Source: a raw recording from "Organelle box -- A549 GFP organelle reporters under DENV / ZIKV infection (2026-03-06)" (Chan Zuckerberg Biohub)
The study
Live A549 human lung adenocarcinoma cells, each well carrying one of six GFP-tagged organelle markers, were imaged in 3D every 6 h on a spinning-disk confocal with dengue virus, Zika virus or no virus (two uninfected replicate wells).

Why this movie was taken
It is one uninfected control field (well A5) from a collection made to follow organelles during infection; 36 fields have this marker (18 uninfected, 9 dengue, 9 Zika). Nobody chose it for what it shows, so it may be uneventful. Left: GFP-tagged ATP1B3, a plasma membrane marker, as the archive's maximum projection, which may not span the cells' whole depth; gamma 0.7, and the brightest parts can saturate. Right: label-free phase, one plane, reconstructed from brightfield. 0.353 µm per pixel. Only 3 frames, at 0, 6 and 12 h after the first frame; later frames had no cells in focus and were cut. Cells can move, divide or detach unseen between frames. Bleaching, drift and focus are not corrected. No channel reports infection, and the predicted nucleus and membrane channels are not shown.

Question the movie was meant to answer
Without virus, do the distribution and brightness of ATP1B3 and the shape, number and arrangement of the cells change over 12 h, and if so, how?

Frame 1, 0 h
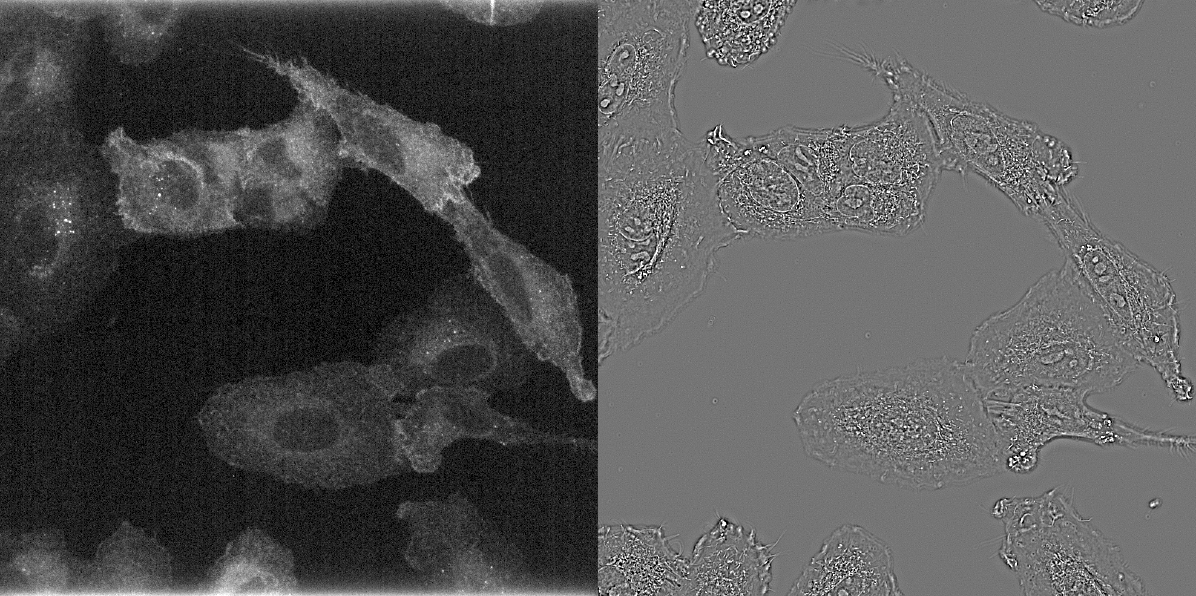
These uninfected A549 cells are a sparse, spreading lung epithelial population, and ATP1B3-GFP reports where they hold the β3 subunit of the Na⁺/K⁺-ATPase. In other work, β subunits assemble with the catalytic α subunit in the ER and help it mature and reach the surface, where the pump exports three Na⁺ for two K⁺ per ATP, sustaining ion gradients and cell volume; endocytosis and recycling adjust the surface pool. This control asks how much that distribution and the cells' arrangement change without virus.

At this first time point the cells are well attached, in loose groups separated by bare substrate. ATP1B3 outlines ruffled edges, fine protrusions and some cell contacts, fitting a surface protein. It also fills cell bodies, leaves nuclei dim and forms puncta near several nuclei. The puncta are probably endosomes, lysosomes or Golgi-related carriers, and the diffuse signal may mix ER with membrane above and below; the dim nuclei suggest that the projection captures little of the upper membrane.

Narrow, elongated cells are brighter than broad, flat ones, through higher expression or more membrane per projected area. Fringed tips and a long, thin tail suggest migration or retraction, but one frame cannot show movement. Phase shows nucleoli and granular cytoplasm, with no widespread rounding or blebbing.

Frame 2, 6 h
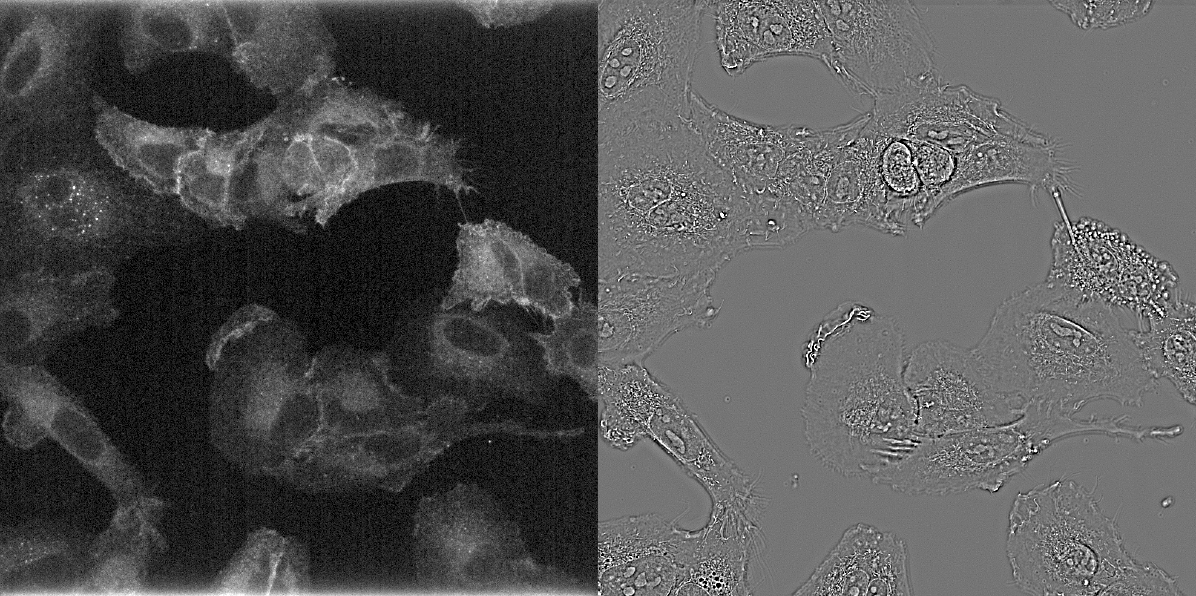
The uninfected cells spread over more of the substrate, from about half to a little over 60% of the field, and some have probably divided, while ATP1B3 stays at surfaces and in cell bodies; its mean brightness within cells falls only about 5%. The chain of elongated cells has broken up: its upper part now probably belongs to a crowded group, joined only by a thin ATP1B3-positive thread to a compact pair below. The thread is probably a retraction fibre or membrane tether.

In that group, two rounded, dense cells press together along a straight ATP1B3-lined boundary, probably daughters in or just after cytokinesis, although mitosis fell between frames. The compact pair is probably a later stage of another division: one elongated cell with one nucleus lay there before, and now an ATP1B3 line separates two nuclei beneath a surface covered in beads, probably blebs or folded membrane not yet used in respreading. Lines at contacts probably brighten because two membranes are seen edge-on, without needing more pump.

Below, a broad cell carries a folded, ATP1B3-rich edge, probably an actin-driven ruffle. More cells crowd there, by division or migration, and an elongated cell with a fan of fibres has entered the bare area nearby. In the broad left-hand cell, puncta surround two adjacent nuclei with no ATP1B3 line between them, consistent with a maintained intracellular pool.

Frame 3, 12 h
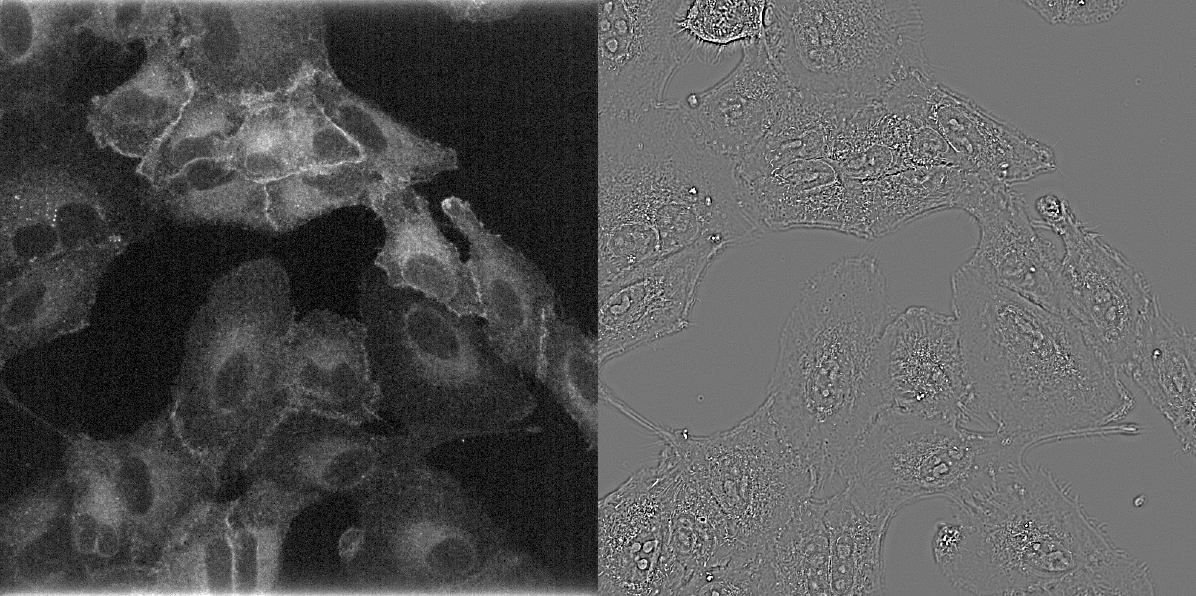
The uninfected cells become a more cohesive, still incomplete layer covering about 70% of the field, with ATP1B3 concentrated along longer, more continuous contacts. In the upper group, ruffled, scalloped margins have given way to thin lines between closely apposed cells, probably as adhesion brings neighbouring membranes together. Double membranes seen edge-on could explain these lines, though stabilisation of the pump there is possible; in other epithelia the β1 subunit binds its counterpart on the next cell (PMC6770782), but that does not establish the same for β3.

The two rounded cells are no longer recognisable and the group still holds about seven nuclei, which fits daughters that respread but does not prove it. The beaded surface below has gone too: two spread neighbours sharing an ATP1B3 line now lie there, and the nearer reaches the upper group where only a thread ran before, so the gap has closed. The broad cell below has lost its folded ruffle and extends a smooth, dim lobe. At the upper field edge, where a cell lay spread at 6 h, one is now rounded with fibres around its rim. This resembles entry into mitosis, but partial detachment produces similar rounding (PMC10165398).

Cell bodies still hold diffuse ATP1B3, while puncta in the left-hand cell are less conspicuous, through trafficking or focus. Mean brightness within cells stays within about 5% of its starting value, so redistribution and rearrangement dominate here without virus.

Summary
These uninfected A549 cells hold ATP1B3, the Na⁺/K⁺-ATPase β3 subunit, at the surface and in the cell body while they spread, probably divide and rebuild their contacts. In other work, β subunits bring the catalytic subunit to the membrane, where the pump sustains ion gradients and cell volume (PMC8192048). At 0 h, loose groups and elongated cells lie on bare substrate, with ATP1B3 on ruffled margins, protrusions, some contacts and perinuclear puncta. By 6 h the elongated chain has separated, leaving an ATP1B3-positive thread. A rounded pair in the upper group and a compact, beaded pair at the other end of the thread are probably two sets of recent daughters, and a broad cell carries a folded ruffle. By 12 h the groups have joined into a more cohesive but incomplete layer, both pairs have apparently respread, the ruffle has gone and ATP1B3 traces long, thin contact lines. The likely process is protrusion and migration giving way locally to adhesion, with division contributing. Most cells remain spread; rounding and surface beading are confined to single cells or pairs, such as a fringed, rounded cell at the upper field edge at 12 h.

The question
Partly answered. Without virus, ATP1B3 distribution changes: ruffled margins and short contacts at 0 and 6 h give way, in the upper group, to longer contact lines at 12 h, while diffuse cell-body signal persists. Bright lines detected inside the cell layer total roughly 70, 115 and 185 µm at the three times; this depends on the threshold and includes a few ruffles. Mean brightness within cells stays within about 5% of its starting value, whereas three other uninfected fields brighten by roughly 15–30% over 12 h, so modest brightening need not indicate infection; bleaching, focus and display scaling limit finer comparison. Cells cover about 50, 62 and 72% of the field. By eye, nuclei rise from about 17 to just under 30 by 6 h and then change little, more than division alone would likely give in 6 h, so cells probably also moved in; the 6 h gaps hide both. One field cannot show how typical this is; it does warn that rearrangement alone need not indicate infection.

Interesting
1. Contact enrichment: ATP1B3 lines are longest between compact cells at 12 h, about two to three times brighter than the cytoplasm beside them. They could reflect retention or adhesion, shown elsewhere for β1 (PMC6770782) but not established here for β3, or simply two membranes seen edge-on. I am confident of the pattern, not the cause. Compare ATP1B3 with a neutral membrane dye in 3D, measure its turnover by FRAP, and deplete it to test adhesion.

2. Cell-to-cell differences: compact cells are about twice as bright as broad ones in all frames. Expression or membrane per area could differ; the pattern is fairly certain, the reason unknown. Integrate signal through the full cell depth and compare it with volume and ATP1B3 protein.

3. Paired nuclei: a broad left-hand cell holds two adjacent nuclei without an ATP1B3 line between them at 6 and 12 h, and perhaps already at 0 h, so the state lasts. Similar cells appear in another uninfected field. Failed cytokinesis, fusion or overlapping cells could explain this; confidence is moderate, since broad cells have faint boundaries. Test with nuclear and junction markers, and image every few minutes to trace its origin.

